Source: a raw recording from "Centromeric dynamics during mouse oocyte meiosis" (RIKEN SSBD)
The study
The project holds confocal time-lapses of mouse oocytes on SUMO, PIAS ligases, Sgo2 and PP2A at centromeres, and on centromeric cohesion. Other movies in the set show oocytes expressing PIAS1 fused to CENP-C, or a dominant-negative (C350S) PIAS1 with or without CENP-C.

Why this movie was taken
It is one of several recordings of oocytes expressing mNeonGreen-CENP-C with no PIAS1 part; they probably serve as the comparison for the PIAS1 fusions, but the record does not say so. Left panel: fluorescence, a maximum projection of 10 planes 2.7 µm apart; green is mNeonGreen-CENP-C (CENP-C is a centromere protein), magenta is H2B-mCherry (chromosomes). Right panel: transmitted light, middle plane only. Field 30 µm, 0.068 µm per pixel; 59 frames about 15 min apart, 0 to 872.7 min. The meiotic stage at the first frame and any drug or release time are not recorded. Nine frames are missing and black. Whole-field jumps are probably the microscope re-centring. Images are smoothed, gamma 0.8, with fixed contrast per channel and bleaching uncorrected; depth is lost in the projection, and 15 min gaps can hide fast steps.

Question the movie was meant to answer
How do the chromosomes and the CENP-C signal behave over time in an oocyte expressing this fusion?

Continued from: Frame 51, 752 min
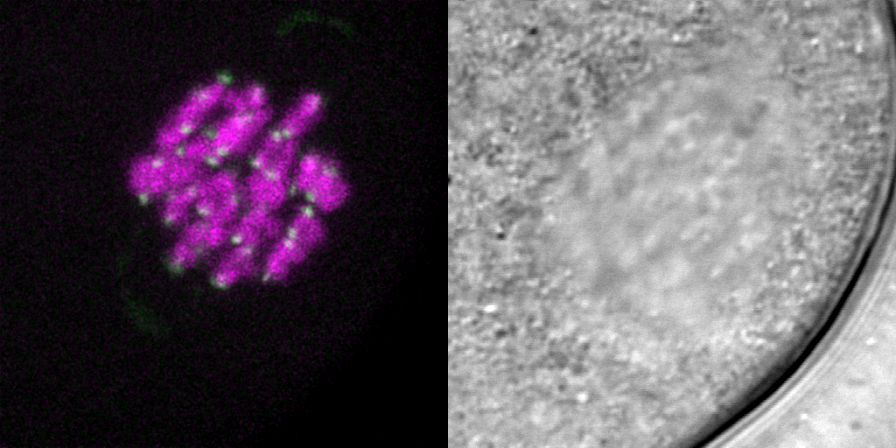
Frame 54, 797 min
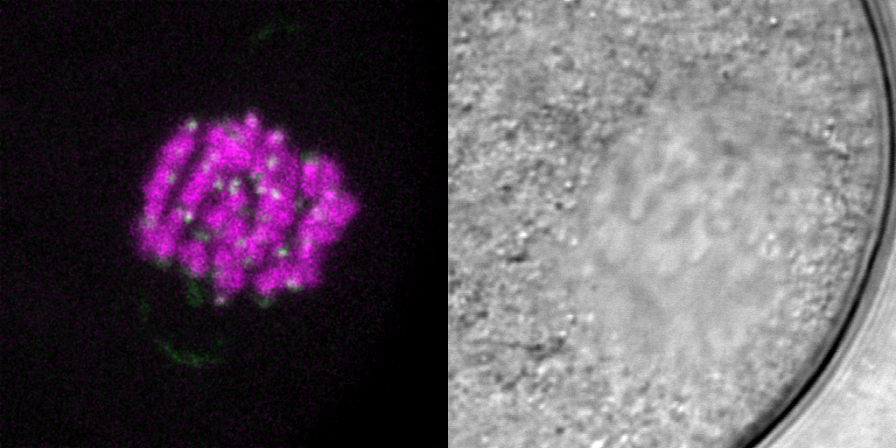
The oocyte remains in metaphase I about 13 hours after nuclear breakdown, with its spindle rocking rather than dividing. By 782 min it seems to turn partway back toward side-on: the array narrows along the spindle axis from about 13 to 10 µm, and an edge rod about 7 µm long shows CENP-C at both ends and H2B continuous between them. At 797 min the array is wider again, about 11 µm, and the rod at that edge carries an extra CENP-C focus partway along, as it did at 767 min. It may therefore be two bivalents overlapping or lying end to end, so its length does not show that full tension has returned. Foci in the array's interior and its rounded outline still suggest an oblique view.

Between 782 and 797 min the bivalents and the line joining the polar CENP-C arcs swing together by nearly 20°, as expected if the spindle turns as a unit. A diffuse CENP-C patch appears between one arc and the chromosomes; it is probably the inward side of a polar ring tilted into view, though a separate assembly is possible.

No two sets form, and the array stays about 13 µm from the cortex, so neither anaphase nor migration is evident.

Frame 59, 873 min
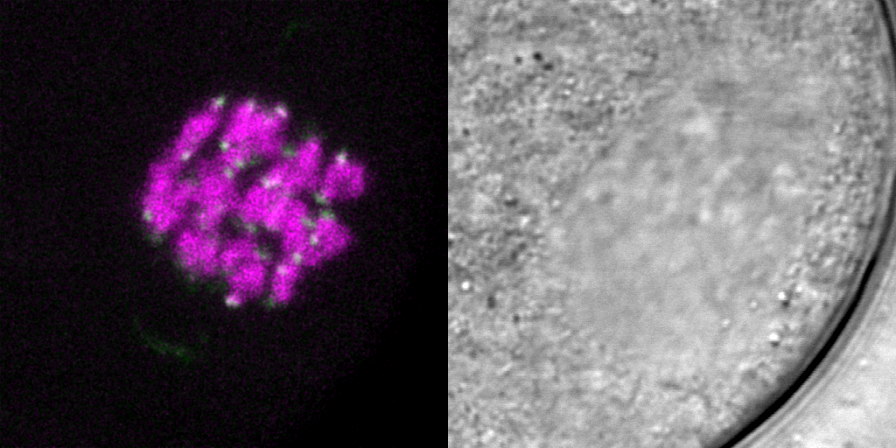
The oocyte ends the recording still in metaphase I, about 14 hours after nuclear breakdown, with homologues that never visibly separated. From 828 min gaps open between its bivalents, and the array becomes rounder, about 12-13 µm across by its H2B, as broad as at 752 min. The polar CENP-C arcs stay roughly 22-23 µm apart. A small further tilt could broaden a disc-shaped plate with little change in pole spacing, so tilt and the plate loosening expected in a long arrest cannot be separated here.

The long edge rod now resolves into at least two bivalents lying end to end, the upper with CENP-C foci only about 4 µm apart. Such short spacing would fit either foreshortening or reduced tension. H2B still links many focus pairs, with no two chromosome sets.

The plate stays about 12-13 µm from the cortex. CENP-C remains in sharp centromeric foci, so the fusion persists at centromeres while anaphase fails. APC/C restraint by the checkpoint is a likely cause, but fusion expression, imaging stress or an inhibitor cannot be distinguished here.

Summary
A meiotic oocyte condenses its bivalents, attaches homologous kinetochores to opposite poles, then normally cleaves arm cohesin to separate homologues. This oocyte completed the first steps but not the last. At 0 min it was in prophase I, with CENP-C at clustered centromeres. By 15 min its germinal vesicle had broken down and chromatin was condensing, coated with CENP-C; this coating receded gradually over the next two to three hours. Bivalents resolved by 45-75 min, and by 105 min many held their centromeres inward around a chromosome-free centre.

From 150 min bivalents were drawn out with CENP-C at both ends, so a bipolar spindle had probably formed. A loose band at 241 min became a clear plate by 481-497 min, after individual bivalents had strayed and rejoined. The array repeatedly opened and narrowed (331, 617, 752 min), probably mainly through spindle tilt, with plate loosening possible by the end. At 873 min homologues still appeared joined, about 14 hours after nuclear breakdown.

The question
The movie answers partly. CENP-C marked centromeres throughout: clustered foci at 0 min, bivalent-end foci from 45 min, and both poleward plate faces at 497 min. Those foci persisted to 873 min, despite the early chromatin coating and extra signal off the chromosomes. The chromosomes condensed, apparently bi-oriented and aligned, but no two sets separated at 617, 752 or 873 min. Segregation and centromeric cohesion afterward therefore cannot be assessed here. Tilt, projection and missing frames obscure tension and individual attachments.

Sibling recordings show that this outcome is not universal. Of three other oocytes expressing the same fusion, L18 separated its homologues by 617 min, nearly ten hours after nuclear breakdown, while L14 and L1 showed no separation in their usable frames. One oocyte with the PIAS1-CENP-C fusion (L1 of 180105) divided between about 391 and 436 min. The fusion is thus compatible with anaphase, but without uninjected controls its contribution to delay or arrest is unknown.

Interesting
1. CENP-C formed an off-chromosome ribbon beside the former nucleus at 30 min, broke into spots on both flanks by 120-135 min, gathered into patches on both sides by 196 min, and became arcs or partial rings near both spindle ends, clearest at 647 min. Mouse MTOCs follow a similar course, as ribbons on the nuclear envelope, then fragments, then two poles (PMC4501430). L14 and L18 also show patches on both sides of the spindle. Pole association is likely; MTOC identity and whether one structure persisted throughout are uncertain. Pericentrin or Cep192 and tubulin labelling, expression titration and endogenous CENP-C staining would test this.

2. Metaphase persisted despite apparent alignment, beyond the 7.5-9.5 hours to polar body extrusion reported for one control strain (PMC2082075). In the imaged midplane the array came from about 17 to 13 µm from the cortex between 316 and about 500 min, then stopped; this may be partial migration or oocyte rotation. Sustained checkpoint signalling is plausible, but fusion expression, imaging stress or an inhibitor could explain the arrest. The missing anaphase is well supported; the cause is not. Mad2 staining, securin or cyclin B1 reporters, Mps1 inhibition, and unimaged and uninjected controls would help.

3. CENP-C coated chromatin at nuclear breakdown, then left the arms slowly: relative to H2B the arm signal was still about three quarters of its 15 min level at 45 min, under half at 105 min and under a third by 166 min. L14 and L18 did the same, and in L18 the chromatin signal rose again as homologues separated, which hints at cell-cycle control of this binding, though compaction or a change in focus could contribute. The coating is clear; its cause, and any link to the strand seen at 0 min, are speculative. Finer time sampling, lower expression, FRAP, CDK1 inhibition and CENP-C mutants lacking nucleosome binding or dimerisation would test it.

